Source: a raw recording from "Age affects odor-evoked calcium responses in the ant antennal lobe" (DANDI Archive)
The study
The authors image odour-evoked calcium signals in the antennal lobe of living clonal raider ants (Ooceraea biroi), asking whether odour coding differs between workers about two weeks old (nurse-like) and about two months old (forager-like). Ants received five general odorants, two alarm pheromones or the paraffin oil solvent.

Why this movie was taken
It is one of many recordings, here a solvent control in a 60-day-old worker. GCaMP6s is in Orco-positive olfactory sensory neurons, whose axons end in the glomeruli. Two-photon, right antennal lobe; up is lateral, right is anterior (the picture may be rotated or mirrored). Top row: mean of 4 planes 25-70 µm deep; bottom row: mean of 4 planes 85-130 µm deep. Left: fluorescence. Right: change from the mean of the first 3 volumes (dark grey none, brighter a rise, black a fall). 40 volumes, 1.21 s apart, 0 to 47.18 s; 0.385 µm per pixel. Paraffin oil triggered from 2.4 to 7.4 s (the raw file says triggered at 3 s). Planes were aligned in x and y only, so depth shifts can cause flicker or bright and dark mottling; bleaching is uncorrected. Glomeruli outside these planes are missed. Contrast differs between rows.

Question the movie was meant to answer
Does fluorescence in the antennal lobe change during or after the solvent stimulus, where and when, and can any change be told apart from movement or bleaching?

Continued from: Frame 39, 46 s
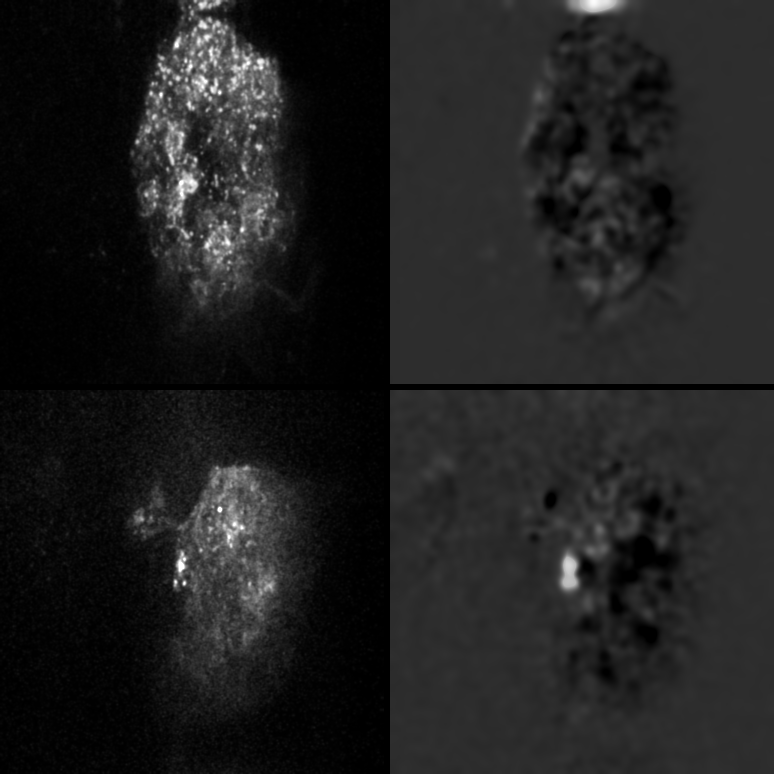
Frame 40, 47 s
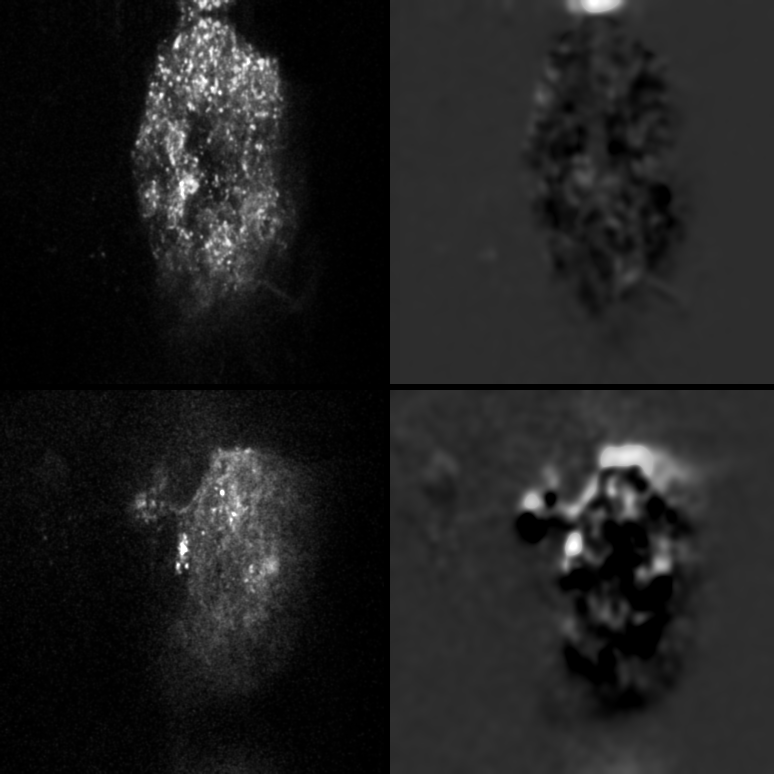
The deep lobe appears displaced laterally again in one volume, ending the aligned state seen at 46 s. Its lateral margin, the strand, the small posterior cluster and the posterior-edge terminals all shift together by the same 6 µm or so as at 40 s, leaving a bright lateral cap and widespread dark gaps where labelled tissue used to lie. Olfactory axons firing or falling silent would not move their puncta as a group. Repeated switching between the same two positions fits alignment failing again in tissue that has stayed displaced. The shallow lobe keeps its outline and its mottling softens further, but the mirror image beyond its tip shows that its planes are still being pulled back.

Followed to their new position, the terminals keep their bright puncta, arrangement and roughly the same brightness; the shorter, more intense rise with a loss medial to it reflects where they now lie, not a change in calcium.

The recording thus ends without a clear glomerular response to the solvent. The terminals brightened during the pulse and never returned to rest, leaving prolonged calcium elevation and a local depth shift unresolved.

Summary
Orco-positive olfactory sensory neurons carry odour signals from the antenna to glomeruli, where spikes admit calcium into their terminals and brighten GCaMP6s. At rest (0 s), terminals fill the shallow lobe as dense puncta around a dimmer core, and the deep lobe more faintly. During the solvent pulse, by 4 s, one compact group of terminals at the deep lobe's posterior edge brightened strongly, its medial puncta two- to fourfold. These terminals kept their punctate arrangement at 12 and 27 s and never returned to rest by 47 s. Prolonged calcium elevation or a lasting local depth shift could explain this.

Both lobes also brightened diffusely at 4 s, by about 5-7%, and were back at baseline by 6 s. Mottling rearranged from 4 s, probably because the tissue moved, while slow losses may include bleaching. From about 29-33 s the lobe probably slid laterally by about 6 µm and stayed there. The bright patch beyond the shallow lobe's tip is a mirror image left by realignment. The deep lobe's jumps at 33, 40, 42, 46 and 47 s switch between the same two positions, as alignment corrects some, all or none of its planes.

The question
The movie answers partly. Fluorescence changed during the pulse at one focal site, the posterior edge of the deep lobe, from 4 s onward. The brief diffuse rise coincided with movement and cannot be called a response. No widespread glomerular response appeared. The 46 s volume shows that sideways movement cannot explain all of the focal rise, because its medial puncta were still about three times their resting brightness with the lobe realigned. Bleaching cannot cause a rise. Depth movement modulates it: the terminals brighten and dim with the surrounding pattern, and some puncta gain while others lose. Whether depth also explains its onset is unresolved. Two other workers given solvent showed no comparable rise at this edge, but long-lasting focal rises occurred there in odour trials of this ant and of another, so it need not be specific to paraffin oil. Airflow is another candidate, since clean air alone activates honey bee glomeruli [PMC8691435]. One trial cannot link the onset to oil, air or chance. The late lateral patch and the deep jumps are alignment effects of a real displacement, not calcium. Gradual dimming cannot be assigned to bleaching alone.

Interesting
1. The posterior-edge terminals stay bright for over 40 s. Puncta lie at the same positions at 0 s, so existing terminals may have gained calcium through tonic firing or damage. Confidence in calcium is low to moderate. Repeated solvent, air-only and no-stimulus trials, with single-plane inspection and a calcium-insensitive red marker, would separate response, spontaneous activity and depth shift.

2. A thin strand joins the small posterior cluster to the deep lobe (12, 40 and 47 s). It may be an axon bundle supplying a separate glomerulus; in another trial of this ant the cluster looks like a rounded, puncta-filled body. I am fairly sure of the connection in projection, but unsure of its identity. High-resolution stacks with synaptic staining and sparse axon tracing would test it.

3. The shallow lobe's core stays dim while its surroundings are densely punctate. It may contain few Orco-positive terminals, or be a tract or interneuron neuropil. The pattern is clear; its cause is a guess. Co-staining for Orco, synapses and local interneurons in several ants would distinguish these.

